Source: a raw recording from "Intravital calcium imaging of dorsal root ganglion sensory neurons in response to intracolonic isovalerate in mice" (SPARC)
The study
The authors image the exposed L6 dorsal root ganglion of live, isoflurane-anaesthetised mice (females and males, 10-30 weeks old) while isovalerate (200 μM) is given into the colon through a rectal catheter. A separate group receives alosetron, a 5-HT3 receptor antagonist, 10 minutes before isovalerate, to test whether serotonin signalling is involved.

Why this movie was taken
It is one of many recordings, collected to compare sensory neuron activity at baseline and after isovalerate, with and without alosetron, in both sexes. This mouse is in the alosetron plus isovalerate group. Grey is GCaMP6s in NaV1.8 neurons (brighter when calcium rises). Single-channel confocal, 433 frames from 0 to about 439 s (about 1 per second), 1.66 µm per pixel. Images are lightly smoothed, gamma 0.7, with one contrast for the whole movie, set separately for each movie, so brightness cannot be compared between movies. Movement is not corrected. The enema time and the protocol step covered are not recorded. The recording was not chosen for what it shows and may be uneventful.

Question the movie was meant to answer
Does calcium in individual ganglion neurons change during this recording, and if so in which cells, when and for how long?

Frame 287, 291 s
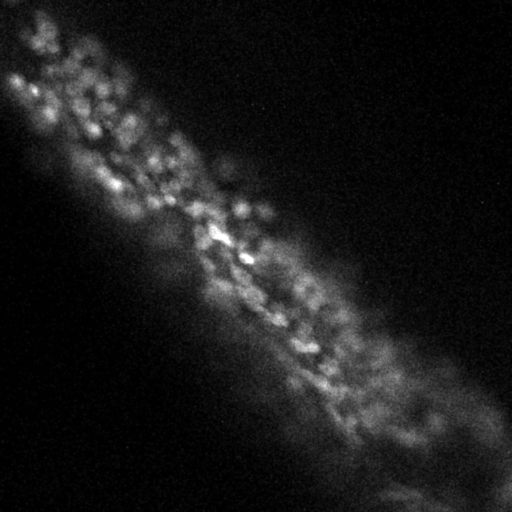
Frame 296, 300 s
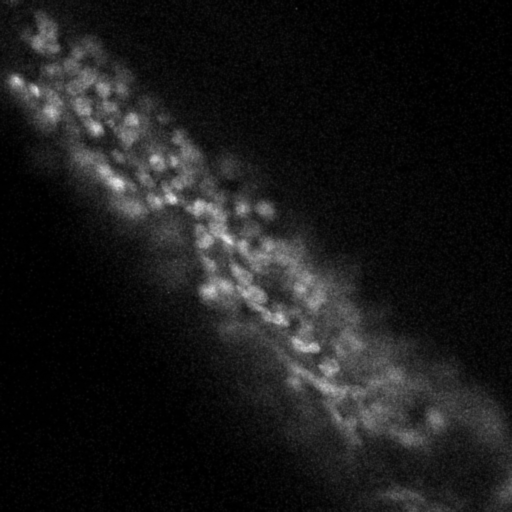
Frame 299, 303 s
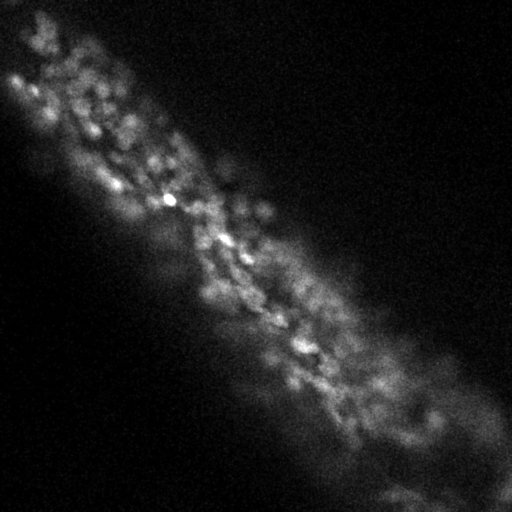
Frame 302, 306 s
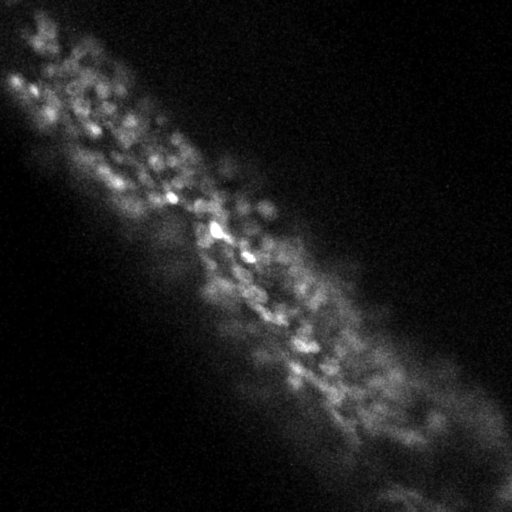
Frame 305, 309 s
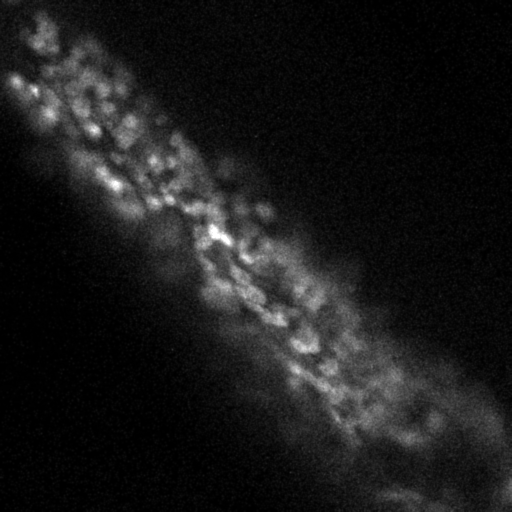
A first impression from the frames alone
The same group of neurons fires together twice, about 12-13 s apart. Seen: several sites rise near 290-292 s and the same sites rise again near 303-305 s: the rounded waist soma (290, 303 s), the elongated profile touching it (about 291, 303 s), the narrow profile beyond (about 291, 303 s), a central-chain profile (292, 305 s) and the small soma at the strand's head (291, 303 s). The close-ups show the same profiles bright at 291 and 303-306 s and mostly near rest at 300-301 s. For the waist soma this is an exception, since its other onsets are about 45-75 s apart. Inference: a shared drive that came twice seems likelier than independent bursting. Candidates are a pelvic or colonic contraction pair, fluid arriving, a limb or body movement, or coupling within the ganglion. A repeated ensemble could mark neurons with a common peripheral territory, which a single cluster could not show.

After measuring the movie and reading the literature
Same sensory neurons fire together twice, seconds apart
In a sensory ganglion of an anaesthetised mouse, 9 of 60 measured bright spots, mostly single neurons, lit up in two bursts about 12 seconds apart, and the same nine lit up close together in the mouse's other recording, which hints at a shared input that the movies cannot identify.

The claim kept is narrow: in this mouse, 9 of 60 measured units took part in two bursts about 12 s apart, and 9 of 9 had onsets within 15 frames in its other recording. Their cause is untested.

After a quiet 14 frames, 13 of 60 units switch on in frames 284-294 and 20 of 60 in 297-306, with no onset in the two frames between. Nine belong to both, including the waist soma, its two narrow neighbours, the strand-head soma and a central-chain profile. Time-shifted data never gave more than five, and the frames show the profiles bright, dim and bright again, though two of the nine do not fully rest between.

The test that the word 'ensemble' needs came out against it within this movie. Several of the nine fire often, and with rate allowed for, the overlap is unremarkable (p 0.06-0.18; another detector gives 7 of 60, p 0.34). Earlier bursts, including another pair about 10 s apart, do not reuse the members.

Image4 of the same mouse supports it. Chosen without that movie, all nine have onsets at frames 71-84, which rate-matched and regional sets seldom reach (p 0.00025 and 0.004). Other window lengths give p 0.003-0.05 and a six-cell core 0.04. Onset order is similar (p 0.02-0.07). It is a broad wave rather than a pair, 5 of 9 join that movie's later burst, and no excess remains outside its bursts. One mouse, nine cells and post hoc windows leave this suggestive.

Could the data handling have made it? No time averaging or selection was involved: all 433 frames were kept. Smoothing, gamma and one-plane blur could blend neighbours or count one neuron twice, and saturation spoils peak heights, but none creates two timed bursts in separate sites. Jitter does grow during the waves, yet it is near one pixel, unrelated to onset rate overall, and quiet upper patches move little. Units were picked by peak brightness in this movie, which favours wave members.

A visceral contraction, catheter or fluid movement, a body movement, or drive within the ganglion could each explain it. The nearest paper opened, PMC12140901, describes vessel-triggered clustered firing in nerve-injured mice and none in sham or normal mice even after phenylephrine. What is left as new is recurrence of a set in L6 of a mouse not described as injured; laminectomy irritation is not excluded.

Bursts of some kind occur in 3 of 5 other movies. The record mentions no synchrony, and the probable source paper could not be opened. The practical point is that cells sharing an event are not independent responders.

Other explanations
1. Chance coincidence, including often-firing cells that join any burst: about 25%. For: rate-weighted overlap in this movie is not significant, and several cells burst by themselves at 55-100 frames with CV about 0.15. Against: 0 of 3000 shifts exceed five shared units, and rate-matched and regional sets rarely match Image4.
2. Local drive in the ganglion (vessel movement, surgical irritation, neuron-glia coupling): about 20%. For: members lie in one part of the ganglion; vessel-triggered clustered firing is published. Against: that study saw none in sham or normal mice, with or without phenylephrine. Vessels are not labelled, so untested.
3. Movement, focus or breathing as artefact: about 3%. For: jitter grows during the waves. Against: single cells brighten by over 100% while neighbours do not, displacement is near 1 px or less globally, and jitter elsewhere brings no bursts.
4. One neuron counted more than once: cannot remove the effect but may lower nine. The three closest pairs correlate 0.26-0.41; some profiles may be processes.
5. Isovalerate response: untestable without enema time.

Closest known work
Nearest opened: PMC12140901 (passages). Same: adjacent DRG neurons firing together in vivo without a recorded stimulus. Differs: nerve-injured L4, triggered by vessel movement through Piezo2; none in sham or normal mice with or without phenylephrine, though U46619 at 30 μM evoked single events in 3 of 7 normal mice. Left as new: co-firing in L6 of mice not described as injured, and recurrence of one set of cells seconds apart and in a second recording, in one mouse. Only passages were read, so recurrence there is not excluded.
PMC8776619, Zheng et al. 2022, the original cluster-firing report: not openable.
PMC11017743 (passages opened): spontaneous activity in L4 DRG, 7.9% of neurons in saline controls; no ensemble result in those passages.
PMC13257258 (passages opened): review of the probable source study; no synchrony in the passages read.
PMC6513768 (abstract only): ex vivo recording of colorectal afferents in L5-S1 DRG.
PMC9330736 (abstract only): neuron-satellite glia interactions in DRG in vivo.

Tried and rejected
Whole-field motion, patch displacement, brightness and sharpness as the cause. Jitter as a timing cue. Reuse of the waves' cells in earlier bursts here: against A, 4 of 16 units at 161-169, 4 of 14 at 170-178 and 5 of 12 at 207-216, none in excess after rate weighting (p 0.34-0.73); against B, 7, 6 and 5, also none (p 0.52-0.85). The 161-169 and 170-178 bursts are about 10 s apart but share only 2 cells, so burst pairs do not in general repeat their members. Threshold sweep: modest excess at low thresholds. Image4 second burst: 5 of 9, p 0.23. Slow displacement in other movies' bursts was not extreme, though at the 84th percentile in 9-7f. Not opened: the two female alosetron movies and 5-7-131. Not run: correction for multiple tests, and a test in a third recording of this mouse, since none was offered.

